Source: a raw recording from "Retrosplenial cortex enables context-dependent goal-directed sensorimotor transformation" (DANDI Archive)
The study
Thirsty head-fixed mice learn to lick for water after a whisker deflection only while one of two background noises plays. The authors ask how context changes cortical activity from sensation to movement, sometimes aiming a blue laser at one cortical site.

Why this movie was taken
One of many sessions, not chosen for what it shows. Awake mouse PB205, left dorsal cortex, widefield through the skull; single cells are not resolved. jRGECO1a: brighter means more population calcium, but blood volume also alters brightness. Probably no ChR2 (line inferred), so a light-only control. One dF/F panel, -1.9% (black) to +8.1% (white), no haemodynamic correction; anterior right, lateral up, midline at bottom. Top right corner is outside the brain. A bright spot under the laser is a light artefact. Pixels 27.8 µm before 2x enlargement; 0.1 s per frame (5 averaged). Four 5 s trials are joined, with jumps at 5, 10 and 15 s. Whisker deflections: 1.0 (brown noise), 6.0, 11.0 s, no lick response; 16.0 s no stimulus (pink noise), first lick ~16.6 s. Laser for 1 s from each time, at (x,y %) (49,17), (49,89), (16,60), (27,89). Approximate atlas positions: whisker S1 (36,42), S2 (34,26), whisker M1/M2 (70,81), tongue/jaw M1 (74,52), retrosplenial (43,90).

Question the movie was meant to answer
Does brightness change after whisker deflection, laser or licking, and where and when?

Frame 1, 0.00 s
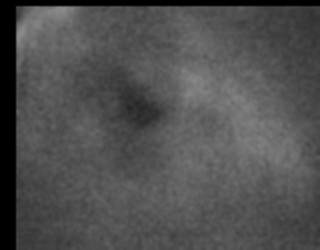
The dorsal cortex of an awake mouse is a sheet of linked sensory and motor areas, and its population calcium is read here through jRGECO1a. A whisker deflection normally excites brainstem and then thalamic neurons, which drive whisker S1 and S2. In other work, these areas recruit whisker motor cortex within tens of milliseconds, while tongue/jaw M1 becomes active around licking. Background noise tells this mouse whether a deflection predicts water, so the question is where along this route the same touch does or does not become a lick. Laser light is added at one site per trial; without ChR2 it should not drive neurons directly.

One second before the first deflection, the cortex is already unevenly active. Most areas sit slightly above the dF/F zero level, and a somewhat brighter band crosses anterolateral cortex toward tongue/jaw M1, perhaps reflecting ongoing face or jaw movement or arousal. The posterolateral edge is also raised. The lowest signal is a patch at or just anterior to whisker S1, near zero, so that region is relatively quiet, possibly because the whiskers are still. Slow blood-volume differences could produce the same pattern, and one frame cannot separate them. This is the pre-stimulus state against which the touch response must be judged.

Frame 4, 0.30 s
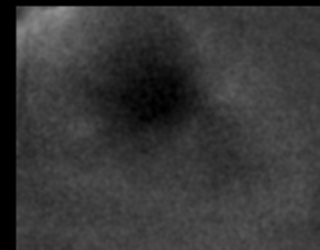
Anterolateral cortex falls quiet on its own, 0.7 s before any touch. The band running toward tongue/jaw M1 loses most of its raised signal within the first 0.1 s, by roughly 2 to 3 percentage points of dF/F. Its anterolateral part then recovers slightly, while the low patch deepens and spreads until it is centred anterior to whisker S1, probably over neighbouring face or limb somatosensory cortex. Medial cortex dims less, and the posterolateral edge stays raised.

Such a drop suggests that local populations stopped firing together, letting jRGECO1a signal decay, as happens in spontaneous cortical fluctuations or when a movement ends; without behaviour video these cannot be separated. Blood volume usually changes over a second or so, so the speed weakens the earlier haemodynamic explanation for the band, although it may still contribute to the deepening patch. The coming touch will therefore arrive on a shifting baseline.

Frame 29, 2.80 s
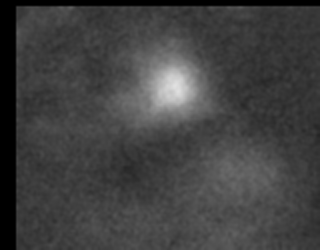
Somatosensory cortex just anterior to whisker S1, probably face or forelimb territory, ends this restless interval with a strong burst, more than a second after the touch. Whisker S1 and its anteromedial border brighten to about +2% at 0.8 s, before the deflection, so a rise there needs no touch. After the 1.0 s deflection whisker S1 falls instead, to about -1% by 1.3 s, while whisker M1/M2 also dims. Lateral to it, cortex anterior to S1 climbs from the display floor to about +1.5% by 1.5 s. Touch, a small movement or rebound could drive this, and glow from the adjacent laser spot overlaps it. The patch is negative again at 2.0 s, and the spot has faded by 2.3 s.

A band reaching forward from whisker S1 rises to about +4% at 2.4 s, its anterior end collapses below zero by 2.6 s, and the site re-ignites near +6.5% at 2.8 s, so two bursts come about 0.4 s apart. A weaker patch between whisker M1/M2 and tongue/jaw M1 stays raised with it, suggesting linked sensorimotor populations. The delay fits face or limb movement, or a spontaneous burst, better than direct touch. In a mouse of this study carrying calcium-insensitive tdTomato, the same region changed by at most about 1 point per frame, which argues against blood volume or brain movement as the main cause.

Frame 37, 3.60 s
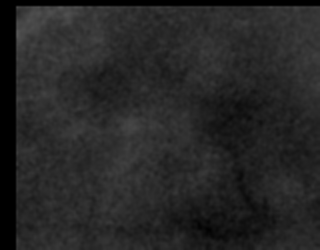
The same somatosensory focus fires in two bursts and then falls quiet. Its calcium peaks around 2.9 s at about +7%, drops to roughly +3% by 3.1 s, and rebounds near +7% at 3.3 s, centred slightly closer to whisker S1. The patch between tongue/jaw M1 and whisker M1/M2 stays raised and at 3.1 and 3.3 s is joined to the focus by a continuous band. Two bursts about 0.4 s apart suggest repeated face or forelimb movement with sensory feedback, though a spontaneous sensorimotor rhythm is possible. Both come well after touch and laser.

By 3.5 s the focus has nearly vanished, and at 3.6 s most areas are near or below zero, lowest beside tongue/jaw M1 and in anteromedial cortex. Firing has probably stopped, but so steep a fall is fast for jRGECO1a decay alone. A thin, dark, vessel-like line in anteromedial cortex suggests that blood volume or slight brain movement also contributes.

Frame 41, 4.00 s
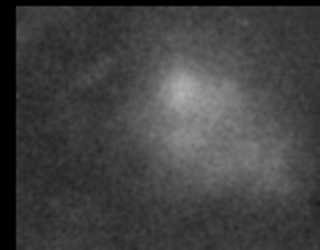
Sensorimotor cortex fires again, and this time the activity recruits much more of frontal cortex. Calcium first rises at 3.7 s in the somatosensory territory anterior to whisker S1, and a compact focus of about +3% forms by 3.8 s with a faint tail toward the midline. By 3.9 s the signal has spread anteriorly and medially. At 4.0 s the focus, now slightly further anterior, reaches about +5%, and a continuous band extends through tongue/jaw M1 into frontal cortex, while whisker S1 and retrosplenial cortex stay low.

Somatosensory cortex therefore leads motor cortex by roughly 0.1 to 0.2 s, perhaps because feedback from a face or forelimb movement recruits motor populations through their reciprocal connections; a spontaneous travelling wave would look similar. This burst begins about 0.4 s after the last, so the rhythm may be continuing. The dark lateral regions of 3.6 s fill within about 0.2 s, too quickly for slow blood volume and more like firing that paused and resumed, whereas medial cortex stays low until about 3.9 s.

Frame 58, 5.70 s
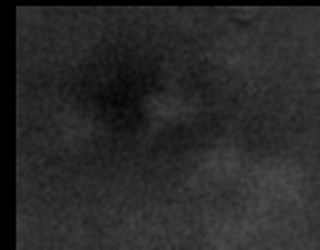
The sensorimotor burst of the first trial winds down, and a separate trial, joined at 5.0 s, opens with two bursts before any touch. By 4.3 s the original somatosensory focus has faded, leaving a diffuse band of about +2% toward frontal cortex that is weaker at 4.6 s. A modest, broader rise follows at 4.8 s.

In the new trial, anterior somatosensory cortex is already near +4% at 5.0 s, and by 5.1 s the activity spreads to around tongue/jaw M1. It then splits around a gap: the focus drops to about zero by 5.3 s while flanking strips, one at the anterior border of whisker S1 and one in orofacial cortex, stay raised. A second burst follows at 5.4 s, reaching medially and leaving a frontal patch toward whisker M1/M2 at 5.6 s. By 5.7 s all of it has collapsed, with whisker S1 and its border with S2 near -1.5%.

Such bursts, again about 0.4 s apart, need neither touch nor laser; movement or spontaneous activity is likelier. Paused firing probably dominates the drop, though increased blood volume may deepen it. The next deflection, 0.3 s away, will probably reach an unusually low whisker S1, where recovery alone could mimic a response.

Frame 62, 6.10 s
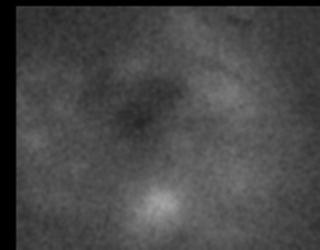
Orofacial cortex starts another burst just before the touch, so the rise around stimulus onset is not simply a whisker response. The low patch deepens and shifts anteriorly at 5.8 s. By 5.9 s calcium is already rising lateral to tongue/jaw M1, probably in face sensorimotor territory, and it peaks near +3% at 6.0 s. An arc of activity then runs back along the lateral side of the quiet patch to S2. This could be early touch input to S2 or the same burst spreading.

At 6.1 s the anterior focus fades while most areas rise to about +1%. Whisker S1 recovers from its trough, but its anteromedial side remains the lowest region, near 0%, so no distinct S1 response stands out. Touch, arousal or movement could contribute to the broad rise, as could scattered laser light. The compact bright spot beside retrosplenial cortex matches this trial's laser site and timing, so it is probably light artefact rather than neural activity.

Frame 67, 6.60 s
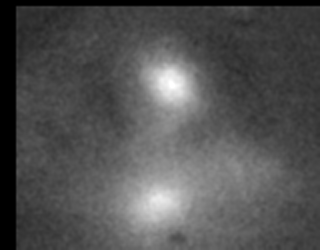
Somatosensory cortex anterior to whisker S1, probably face or forelimb territory, fires twice soon after the touch. The low patch fills by 6.2 s, a focus ignites to about +5.5% at 6.3 to 6.4 s, collapses to about +2% at 6.5 s, then rebounds to near the +8% ceiling at 6.6 s. A frontal patch between tongue/jaw M1 and whisker M1/M2, already faintly raised at 6.2 s, strengthens with the first burst but follows the second only weakly. Whisker S1 itself stays near +0.6 to +0.8%, with no separate touch response.

The touch may have triggered a small movement whose feedback drives this site, but similar bursts occurred without touch, so chance remains possible. The two peaks are about 0.3 s apart, close to the earlier spacing, so a loose rhythm remains plausible. The one-frame collapse is faster than the 110 to 180 ms half-decay reported for Thy1-jRGECO1a neurons [PMC6181368], which suggests that firing stopped abruptly and was perhaps actively suppressed. Raised posterolateral edge signal, the best sign of brain movement here, does not change with it.

The laser spot keeps brightening for about 0.4 s after onset. Blue light is known to photoswitch jRGECO1a to a brighter state without calcium [PMC4846379], so this probably does not report local firing.

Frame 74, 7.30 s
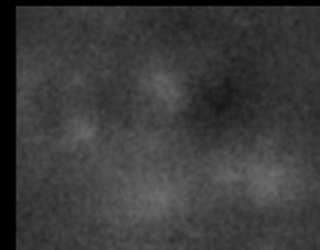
Anterior somatosensory cortex fires a third and strongest burst, then falls quiet while frontal cortex stays active slightly longer. After one-frame collapse at 6.8 s, the focus reaches the display ceiling at 7.0 to 7.1 s and fades to about +1.5% by 7.3 s. The frontal patch between tongue/jaw M1 and whisker M1/M2 strengthens, shifts anteriorly and is the more active site at 7.3 s, suggesting somatosensory-to-motor recruitment. Bursts recur every 0.3 to 0.4 s here, so repeated face or forelimb movement is plausible. At 6.8 s orofacial cortex also drops below zero, so the pause reaches neighbouring populations; faint vessel-like streaks appear then, but in a calcium-insensitive tdTomato mouse of this study, this region never fell by more than about 0.7 points per frame, so brain movement is unlikely to explain a drop of nearly 5 points.

The laser spot fades over about 0.3 s after offset instead of vanishing. Scattered light alone would stop at once, so this supports reversible jRGECO1a photoswitching, although decaying calcium from real firing is not excluded. A faint posterior spot, probably parietal or visual cortex, emerges at 7.1 to 7.2 s; its cause is unclear.

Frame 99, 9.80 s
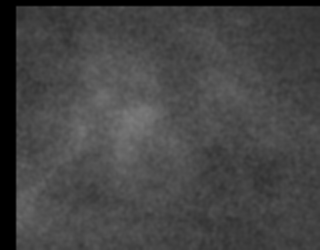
The large sensorimotor bursts give way to weaker ones at nearly the same somatosensory site, with no sign of a delayed lick-related response to the touch. By 7.7 s the frontal patch and the medial signal near the earlier laser site have gone, and most of cortex sits near 0%. Cortex anterior to whisker S1 then rises to only about +3% at 8.0, 8.4 and 8.7 s, stepping slightly further anterior each time and dipping in between. A band through orofacial cortex joins at 8.1 to 8.4 s. These peaks keep the 0.3 to 0.4 s spacing of the stronger bursts, so the same population is probably being driven, only more weakly.

From 8.8 s the pattern scatters: calcium reaches about +2% medial to whisker S1 and near tongue/jaw M1 at 9.0 s, and in two lateral patches at 9.4 s, while medial frontal cortex is low. By 9.8 s, activity has gathered beside whisker S1. These shifting pairings suggest spontaneous fluctuations or small whisker and face movements.

The posterolateral edge brightens at 7.7 to 8.4 s and 9.1 to 9.5 s and turns dark at 8.7 s, without following the focal activity, so it probably reports brain movement or edge light rather than the bursts. My earlier reading of that raised edge as neural activity therefore looks less secure.

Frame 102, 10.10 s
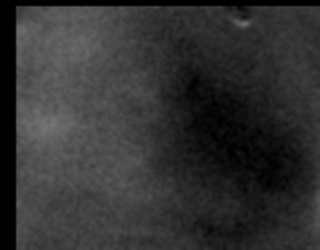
A third trial is joined at 10.0 s, so the sudden change of pattern there is a cut between two cortical states, not a transition the cortex made. In the last 0.1 s of the second trial, the weak activity beside whisker S1 extends medially, while the posterolateral edge flashes again, probably from brain movement.

The new trial opens with frontal and orofacial cortex quiet, the reverse of the second trial's start. Within 0.1 s the low band between anterior somatosensory cortex, tongue/jaw M1 and whisker M1/M2 broadens and deepens to about -1.5%, while posterior cortex, probably visual or parietal, stays near +1 to +2%. These populations have probably just stopped firing together, perhaps as a movement ended. The paired bright and dark crescent at the anterolateral edge suggests a shifted brain, but it barely changes as the band deepens, so that shift alone explains the fall poorly; blood volume may contribute. Touch is still 0.9 s away.

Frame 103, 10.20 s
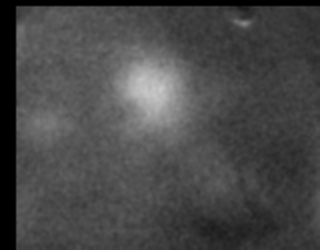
Somatosensory cortex at the anterolateral side of whisker S1 bursts about 0.8 s before the coming touch, with no laser on, so this activity starts without either stimulus. Within a single 0.1 s frame its calcium jumps from near 0% to about +5 to +6%, in a compact focus with a weaker tail toward the midline. Synchronous local firing explains this far better than blood volume, and the nearly unchanged anterolateral crescent argues against brain movement. A spontaneous face, whisker or forelimb movement is a plausible cause, but an internally generated burst is also possible.

The low band recovers to around +0.5%, and a faint patch of about +1.5% appears near whisker M1/M2, perhaps as motor populations join in; medial frontal cortex stays low. One frame cannot show which area led. The trough at 10.1 s now looks more like a brief pause before a burst than the end of activity. The weak posterior spot persists, apparently independent of the burst.

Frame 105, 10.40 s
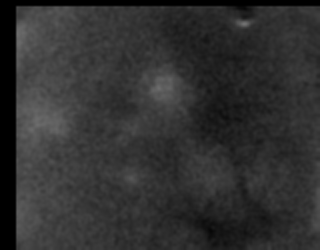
The burst ends within about 0.1 s, leaving a brief link between somatosensory and frontal cortex before any touch or laser. By 10.3 s the focus beside whisker S1 has fallen from about +5.5% to +2% or less. A weak band now joins it to the patch just posterolateral to whisker M1/M2, which strengthens only slightly. Somatosensory cortex therefore peaks first, consistent with movement feedback reaching motor populations, although spreading spontaneous activity would look similar.

A strip from lateral face cortex through tongue/jaw M1 simultaneously drops to about -1.3%, then partly recovers by 10.4 s. Orofacial populations may pause as the medial band stays active. The focus falls faster than the 110 to 180 ms half-decay reported for Thy1-jRGECO1a neurons [PMC6181368], so firing probably stopped abruptly, perhaps helped by local inhibition. The steady anterolateral crescent and unchanged posterolateral edge argue against brain movement, and blood volume is too slow to lead this fall.

At 10.4 s a smaller focus, about +2%, sits slightly further anterior: a remnant or weak re-ignition. The posterior spot persists, still apparently independent.

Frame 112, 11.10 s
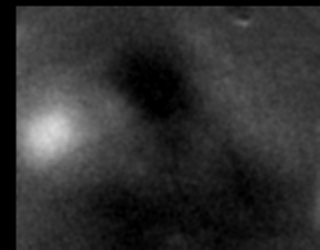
Somatosensory cortex anterior to whisker S1 falls into a deep quiet state before the touch, while orofacial cortex begins to recover separately. The small focus collapses at 10.6 s, and by 10.8 s a trough below the -1.9% display floor extends toward whisker M1/M2. It shrinks from its anterior end, and a band through tongue/jaw M1 rises to about +2% by 11.0 s. Paused firing after the burst is plausible; delayed blood-volume increase probably deepens it, while the steady anterolateral crescent argues against a large brain shift.

At 11.1 s, posterior cortex jumps to about +6.5%, within 1 mm of the nominal laser site. Its timing favours light artefact, perhaps with jRGECO1a photoactivation, but the weaker pre-laser spot there leaves room for real activity.

Whisker S1 rises from near 0% to about +1%, possibly touch input, but trough recovery and laser glow overlap it. Whisker M1/M2 and retrosplenial cortex stay low, so no motor recruitment is evident yet.

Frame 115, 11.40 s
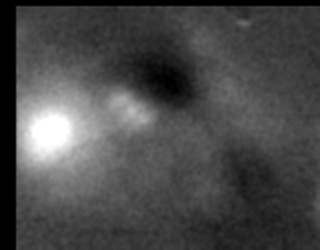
Whisker S1 now becomes distinctly active, the first clear rise there after a touch in this movie. A faint patch appears 0.2 s after the deflection, stays weak at 11.3 s, then reaches roughly +3 to +4% by 11.4 s as a compact, elongated focus at whisker S1 and its anterior border. A dimmer gap separates it from the laser glow, so local firing is likelier than scattered light. The early patch could be touch input; the later jump looks like a second phase, from recurrent activity or the mouse moving its whiskers, though earlier spontaneous bursts nearby leave chance possible.

Adjacent anterior somatosensory cortex stays in its trough, which is only beginning to shrink. Medial and retrosplenial cortex recover broadly by about 1 to 2 percentage points, while whisker M1/M2 remains comparatively low, so strong motor recruitment is still absent.

The laser spot climbs gradually to the display ceiling, again favouring jRGECO1a photoactivation on top of scattered light.

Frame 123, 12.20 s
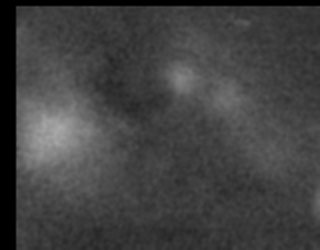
Activity moves from whisker S1 into frontal and orofacial cortex, although the mouse makes no lick response. The S1 focus holds until 11.5 s, when a faint patch of about +2% appears just posterolateral to the whisker M1/M2 site. By 11.7 s S1 is fading and two foci emerge farther anterior, in probable face somatosensory cortex and lateral to tongue/jaw M1; they reach about +4% at 11.8 s, while the earlier trough behind them fills.

This order could reflect S1 output recruiting motor populations, but the delay of 0.5 to 0.8 s after touch is far longer than direct relay. Whisker or face movement with feedback, or spontaneous spread, is likelier. The foci fade by 12.1 s, then both reappear at +2 to +3% at 12.2 s, recalling the earlier repeated bursts. The anterior border of whisker S1 now sits slightly below zero.

After laser offset its spot declines gradually and is still near half its height, about +4%, at 12.2 s, consistent with slow relaxation of photoswitched jRGECO1a.

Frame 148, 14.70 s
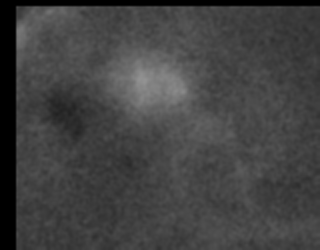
Sensorimotor cortex keeps switching between anterior somatosensory and orofacial populations, well after the touch and laser and with no lick response. Cortex lateral to tongue/jaw M1 is near +3.5% at 12.3 to 12.5 s, then calcium gathers into a compact focus of about +3.5% in probable face or forelimb somatosensory cortex at 12.6 s. By 12.9 to 13.0 s that focus has given way to an oblique band of about +4% running through tongue/jaw M1, and by 13.4 s both territories are active together. The two thus rise in turn, each every 0.5 to 0.8 s, with neither consistently first. Continuing face or forelimb movement with feedback is plausible, though spontaneous activity is possible.

Frontal activity has gone by 13.9 s. The somatosensory focus then re-forms from 14.1 s, peaks near +4% at 14.5 s and broadens toward whisker S1, staying above +3% to 14.7 s without collapsing or strongly recruiting motor cortex. This looks more like sustained drive than the earlier brief bursts.

The laser spot relaxes to baseline by about 12.6 s. A small patch beside its site dips just below zero by 14.7 s, about two seconds later, so paused firing or blood volume is likelier than a laser after-effect.

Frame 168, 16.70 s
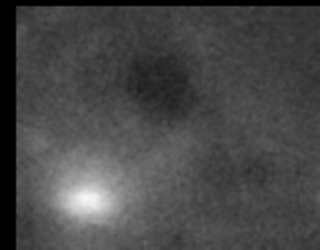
Sensorimotor cortex fires repeated strong bursts before the fourth trial's laser, then falls quiet as the mouse approaches its first lick without any touch. A cut at 15.0 s separates this trial from the last. Somatosensory cortex anterior to whisker S1 is near +5.5% at 15.0 s, falls to +2% at 15.1 s, reaches nearly +8% at 15.3 s, drops below zero at 15.6 s and rebounds to the display ceiling at 15.8 s. At 15.6 s orofacial cortex and tongue/jaw M1 pause too. A frontal patch toward whisker M1/M2 rises with each burst and peaks near +4% at 15.9 s, one frame after the somatosensory focus, again as if recruited by it.

By 16.0 s the focus weakens and stretches medially toward whisker S1, and by 16.1 to 16.2 s it and the frontal patch have faded, so the bursts stop about 0.4 s before the lick. They could belong to preparation, but similar bursts appeared without licking, so whisker, face or forelimb movement remains likely. Orofacial cortex then rises slightly, to about +1.4% at tongue/jaw M1 by 16.3 s, within the range seen without licking. At 16.7 s the former focus lies near -0.5%, from paused firing or increased blood volume.

Tongue/jaw M1 shows no distinct rise at 16.7 s, about 0.1 s after the first lick; it may be brief, weak or still developing. The intense posteromedial spot again fits laser artefact.

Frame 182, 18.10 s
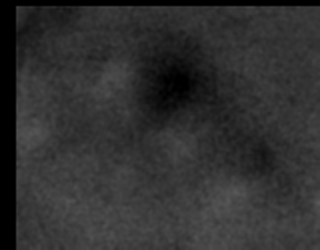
Anterior somatosensory cortex bursts again just after the first lick, then sinks into deep quiet, while tongue/jaw M1 stays weak. The site jumps from below zero to about +4% at 16.8 s, roughly 0.2 s after the lick, flickers at 16.9 to 17.0 s, and reaches about +6.5% at 17.1 s, before dropping to +2% one frame later. Feedback from tongue, jaw or forelimb movement during licking could drive it. Lick-locking is not established, because the same site burst just as strongly before the lick and in trials without one.

Tongue/jaw M1 itself reaches only about +1.2 to +1.6% at 16.8, 17.1 and 17.3 s, less than in the unlicked trial before, although a weak band lateral to it reaches nearly +3% at 17.3 s. Rapid single-lick activity may be blurred at this frame rate. The somatosensory site falls to the display floor at 17.5 s, partly refills at 17.6 s, and returns to the floor at 18.1 s with a low arm between tongue/jaw and whisker motor cortex. Meanwhile a small patch between whisker S1 and S2 reaches about +2.5% at 17.7 to 17.8 s, and whisker M1/M2 stays slightly raised. Paused firing after strong activity is plausible, and delayed blood volume may deepen it.

The laser spot decays from 17.0 s to near baseline by about 17.4 s, again fitting jRGECO1a photoswitching.

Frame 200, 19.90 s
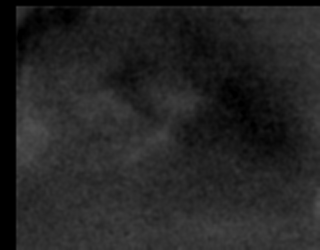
Anterior somatosensory cortex switches from its trough back into repeated bursts, about 1.7 s after the first lick and well after laser offset. The low site climbs from the display floor to about +3.5% by 18.3 to 18.4 s and weakens at 18.5 to 18.6 s. By 18.7 s the focus, slightly nearer whisker S1, reaches about +4% and sends a broad band anteromedially between whisker and tongue/jaw motor cortex. It is negative at 19.0 s and back near +3% at 19.1 s, with a last rise toward face cortex, almost +4%, at 19.8 s. Peaks 0.3 to 0.4 s apart repeat the spacing seen before any lick. So rapid a reversal weakens my blood-volume explanation for the trough; a synchronised pause then rebound is likelier. Later licks or face or forelimb movement could drive the bursts, but similar ones occurred without licking.

At 19.0 s only a small focus between whisker S1 and S2 stands out, recalling the one at 17.8 s. Posteromedial cortex near the former laser site rises at 18.7 s and dips by 19.3 s, too late for direct light artefact. By 19.9 s a band beside tongue/jaw M1 is near the floor, from paused firing, increased blood volume or both. Touch and licking never dominate these recurring bursts.

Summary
Dorsal cortex links whisker, face and limb sensory areas with frontal motor areas, and jRGECO1a reports their pooled calcium. In all four joined trials, ongoing sensorimotor activity dominated touch and licking. Somatosensory cortex anterior to whisker S1, probably face or forelimb territory, burst at 2.4 to 4.0, 5.0 to 5.6, 6.3 to 7.2, more weakly at 8.0 to 8.7, at 12.6 to 13.4, 15.0 to 16.0, 16.8 to 17.1 and 18.3 to 19.8 s. A related focus beside whisker S1 burst at 10.2 s, before touch. Frontal cortex between whisker and tongue/jaw M1 often joined in, sometimes 0.1 to 0.2 s later.

Troughs separated bursts, as at 5.8, 10.8, 15.6, 17.5 and 18.1 s. They probably reflect paused firing, with blood volume deepening the slower ones. In a tdTomato mouse of the same study, whose signal ignores calcium, this region never changed by more than about 1 point per frame, against 4 to 6 here, so the bursts are unlikely to be blood or brain movement. Whisker S1 rose distinctly after only the third touch, from about 11.1 s to a peak at 11.4 to 11.5 s, followed by orofacial foci at 11.7 to 11.8 s without licking. Movement with sensory feedback could drive the bursts, but spontaneous cortical activity remains possible.

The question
The movie answers this partly. Brightness changes after every event, but it also changes without them (0.0 to 0.9, 5.0 to 5.7, 10.1 to 10.8, 15.0 to 15.9 s).

- Touch: whisker S1 rises clearly only at 11.2 to 11.5 s, to its highest value in the movie. Its late peak may reflect movement. S1 fell after 1.0 s and only recovered from a trough around 6.0 s.
- Laser: local spots follow the sites and timing, faintly in trial one and strongly later. They fit light artefact; no reliable distant effect is evident. Spots lie up to about a tenth of the field from their nominal sites, so area names are approximate.
- Licking: anterior somatosensory cortex bursts about 0.2 and 0.5 s after the first lick (16.8, 17.1 s), then falls to the floor at 17.5 s. Similar bursts precede the lick and occur without one. Tongue/jaw M1 rises no more than in unlicked trials.

Single trials cannot test context, since pink noise came without touch and brown-noise touches were all unlicked.

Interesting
1. Loosely rhythmic bursts. Anterior somatosensory peaks often recur every 0.3 to 0.5 s (2.4 to 3.8, 6.3 to 7.0, 8.0 to 8.7, 18.4 to 19.1 s), sometimes leading frontal cortex; another session of this mouse shows the same site and frontal patch. They may report repeated face or forelimb movement. I am confident of the recurrence, but unsure of its cause. At ten frames per second, a faster rhythm such as licking could appear slowed. Faster imaging with face and paw video, then blocking the sensory nerve, would test it.

2. Neighbouring territories with opposite signals. At 11.4 s whisker S1 is active beside a deep anterior trough that preceded the touch; 0.8 s shows the same pairing without touch. Separate networks or lateral inhibition could keep them apart; so could leftover blood volume. Confidence is low to moderate. Haemodynamic correction and electrical recordings from both sites, across many touches, would separate these.

3. Slow laser signal. The spot climbs during light and fades over about 0.3 to 0.5 s, with similar timing at different sites. Blue light photoswitches purified jRGECO1a without calcium [PMC4846379], which fits. Confidence is moderate to high, as real calcium could still contribute. Repeating the light with firing blocked, and in mice with a calcium-insensitive red protein, would test it.

